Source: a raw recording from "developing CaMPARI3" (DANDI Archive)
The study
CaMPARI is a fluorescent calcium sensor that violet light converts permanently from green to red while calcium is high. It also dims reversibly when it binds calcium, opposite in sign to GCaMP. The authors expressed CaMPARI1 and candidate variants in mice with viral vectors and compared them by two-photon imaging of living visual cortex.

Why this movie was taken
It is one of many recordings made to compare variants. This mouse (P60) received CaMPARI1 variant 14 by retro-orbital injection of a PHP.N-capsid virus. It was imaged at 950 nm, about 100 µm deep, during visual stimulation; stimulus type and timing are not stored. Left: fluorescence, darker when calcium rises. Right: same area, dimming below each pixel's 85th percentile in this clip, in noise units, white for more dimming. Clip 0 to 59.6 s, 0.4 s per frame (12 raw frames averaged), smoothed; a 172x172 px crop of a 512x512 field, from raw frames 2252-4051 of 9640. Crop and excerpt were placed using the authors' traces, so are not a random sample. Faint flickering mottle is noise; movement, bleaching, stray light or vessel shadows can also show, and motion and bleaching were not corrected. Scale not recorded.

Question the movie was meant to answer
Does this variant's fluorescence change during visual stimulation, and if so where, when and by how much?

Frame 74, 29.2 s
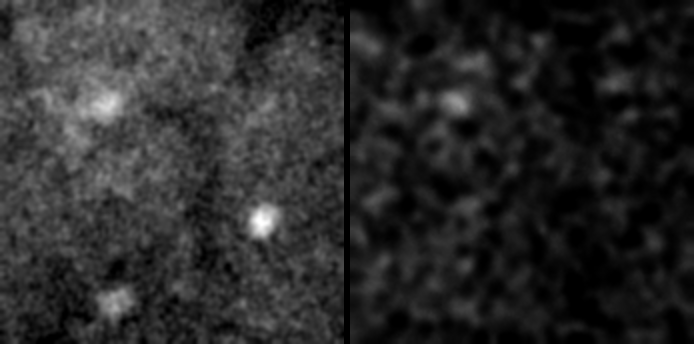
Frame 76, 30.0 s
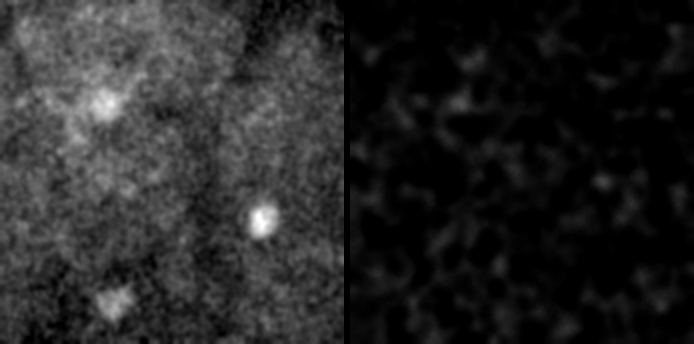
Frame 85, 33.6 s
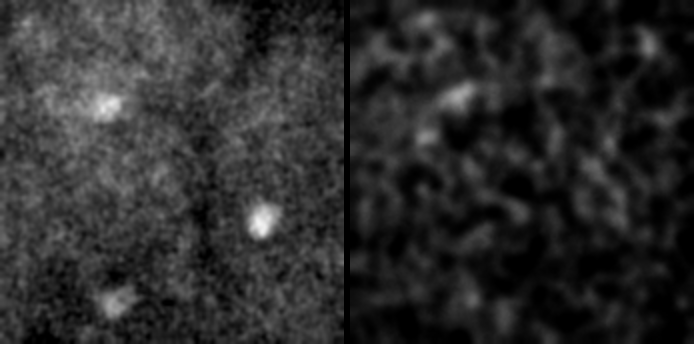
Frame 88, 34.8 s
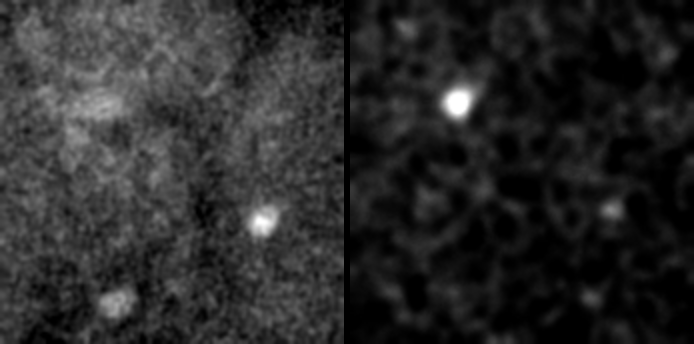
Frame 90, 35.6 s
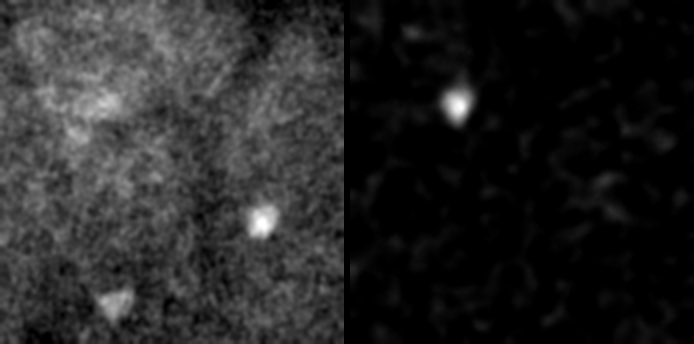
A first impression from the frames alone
Large, reversible dimming confined to the upper soma, outlasting the haze. Seen: one compact body-sized patch reaches about 54% loss at 34.8 s. It is still strong at 35.6 s, when the surroundings are almost silent, and light returns fully by 39.6 s. The other somata dip only modestly, with the haze. Known: the unconverted sensor dims reversibly on binding calcium. Inference: a spike burst is the best reading, so a sensor of this family may give a very large single-event somatic signal in vivo. A loss of about half a cell's light in one trial is useful for comparing variants. A local depth shift is not formally excluded.

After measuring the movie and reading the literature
One neuron dims about 17 percent and recovers
One nerve cell in a living mouse's visual cortex darkened for about five seconds and then recovered, as this calcium sensor is designed to do when a cell becomes active; the reported "half its light" applies only to how far the cell stands out from its surroundings, while its raw brightness fell by 16-21%.

What could not be tested comes first: there is no electrical record, inert marker, z-stack or stimulus timing, so calcium as the cause is inferred. What is seen is one event in one of three bright cell bodies.

A nerve cell that fires lets calcium in, and this sensor answers by going dark. The upper body darkens from about 33.2 s, is darkest at 34.8 s and regains its pre-event contrast at about 38.8 s. The dark patch has the body's size and place. The whole field dims slightly too, darkest at 34.0 s; at 35.6 s the haze has mostly lifted while the body's contrast is still 37% down. So 'reversible and outlasting the haze' is confirmed.

'About 54% loss' is not loss of the cell's light. It is reproduced only as loss of contrast with the surroundings against the clip's 85th percentile; against the seconds before it is 49%. Raw brightness falls 17.6-20.6%. The detector offset is unknown, so the true fraction is probably larger, but haze pulls the other way: regressing it out leaves a drop equal to 13% of the body's usual brightness.

Could movement do it? The right-hand body moved 0.38 px during the event, more than in 91% of blocks, which counts against a clean reading. But a 1 px shift costs at most 3% of contrast, about 6 px would be needed, and blurring dims all three bodies alike instead of one. Elsewhere the picture fits its reference as in quiet frames, though that test misses blur and small plane changes. A local axial tilt remains possible but unlikely.

Could processing do it? Averaging 12 frames and smoothing over 0.4 s blur its timing but cannot make a five-second dip in one body. The selection of crop and excerpt explains why a clear dip is shown and forbids any rate.

By a fixed rule, 5 of 16 bright bodies in six movies had such an event: 2 of 3 here and 3 of 13 in the others, in 2 of 5 movies. Two of the five are only weakly separated from haze. A variant 9 cell dimmed twice as much with little haze.

A calcium transient is the best reading (about 0.87); 'spike burst' goes further than the data. The recovery is of the order of purified CaMPARI1's calcium release, 0.29 per s.

The phenomenon is known. CaMPARI1 bodies in mouse visual cortex dim under gratings at 950 nm, median peak -0.105 (PMC9871923). I found no paper for this dataset. Only the variant is new, and one selected cell cannot show that it is exceptional. This is the sensor working as designed.

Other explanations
1. Movement or depth shift (about 0.06). For: right body displaced 0.38 px during the event (SD 0.16); its centroid 0.43 px (SD 0.25). Against: whole-image shift within 0.15 px; lateral shift of 6 px would be needed for a 34-48% contrast loss, 1 px gives at most 3%; any blur dims all three bodies about equally (blur 4: 30/35/30%), unlike 49/8/7%; displacement does not track soma contrast outside the event (r 0.16, -0.24); image fit elsewhere as good as in quiet frames (residual SD 4.29 versus 4.13-4.29), while injected 1-2 px shift or 20-50% plane mixing raised it to 4.9-9.1. Limit: blur, 0.5 px shift and 10% mixing are not detected by that SD, controls are synthetic, and no z-stack exists; a local axial tilt is not formally excluded.
2. Haze (neuropil, light, haemodynamics) leaking into the ROI (about 0.05 for the whole event). It explains part: slope 2.26, 72% of variance outside the event. But the drop left after regression is -54 units (13% of the soma's 85th-percentile brightness) and peaks later than the haze.
3. Vessel shadow or passing absorber (about 0.02). Footprint matches the body; no moving shadow seen.
4. Display or codec artefact (<0.01). Visible in the left raw panel; saturation 0.03% of pixels.

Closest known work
Nearest: PMC9871923 (opened): CaMPARI1 and CaMPARI2 in mouse V1, two-photon at 950 nm, drifting gratings; fluorescence decreases in responsive somata with example traces (Fig. 4A by caption, not viewable); median peak dF/F -0.105 +/- 0.035 for CaMPARI1. Same: reversible somatic dimming in same area and wavelength. Differs: variant 14, systemic PHP.N delivery, one event, no stimulus times; -17 to -21% raw exceeds that median but is not shown to exceed its distribution. Left as new: only the variant.
PMC6202339 (opened): CaMPARI2 responses in V1 (Fig. 4b caption); purified CaMPARI1 dF/F 5.9 and k_off 0.29 per s, so a loss of half is within sensor range.
PMC7492087 (opened): rsCaMPARI, activity-dependent dimming of 40-60% in cultured neurons, but needs marking light and an erasing pulse; different mechanism.
PMC10570384 (opened): CaMPARI snapshots in freely moving mice; passages read concern photoconversion, not live dimming.
Fosque et al. 2015, the original CaMPARI paper, was not found in the search; known here only through PMC9871923.

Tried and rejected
Whole-image drift (no); local motion of each body (right body moved 0.38 px, too little to explain the loss); shift and blur needed to mimic the loss (6 px, or a blur that would dim all three bodies); affine image-fit test for focus with injected shifts, blur and plane mixing (sensitive to large changes only); ROI radius and annulus (robust); neuropil weight 0.7-2.26 (drop 11-15% of the 85th-percentile brightness); regression on haze (event survives). Per-pixel z-map was weak (-5.4 against -3.9 elsewhere). Exponential recovery fit judged ill-constrained.

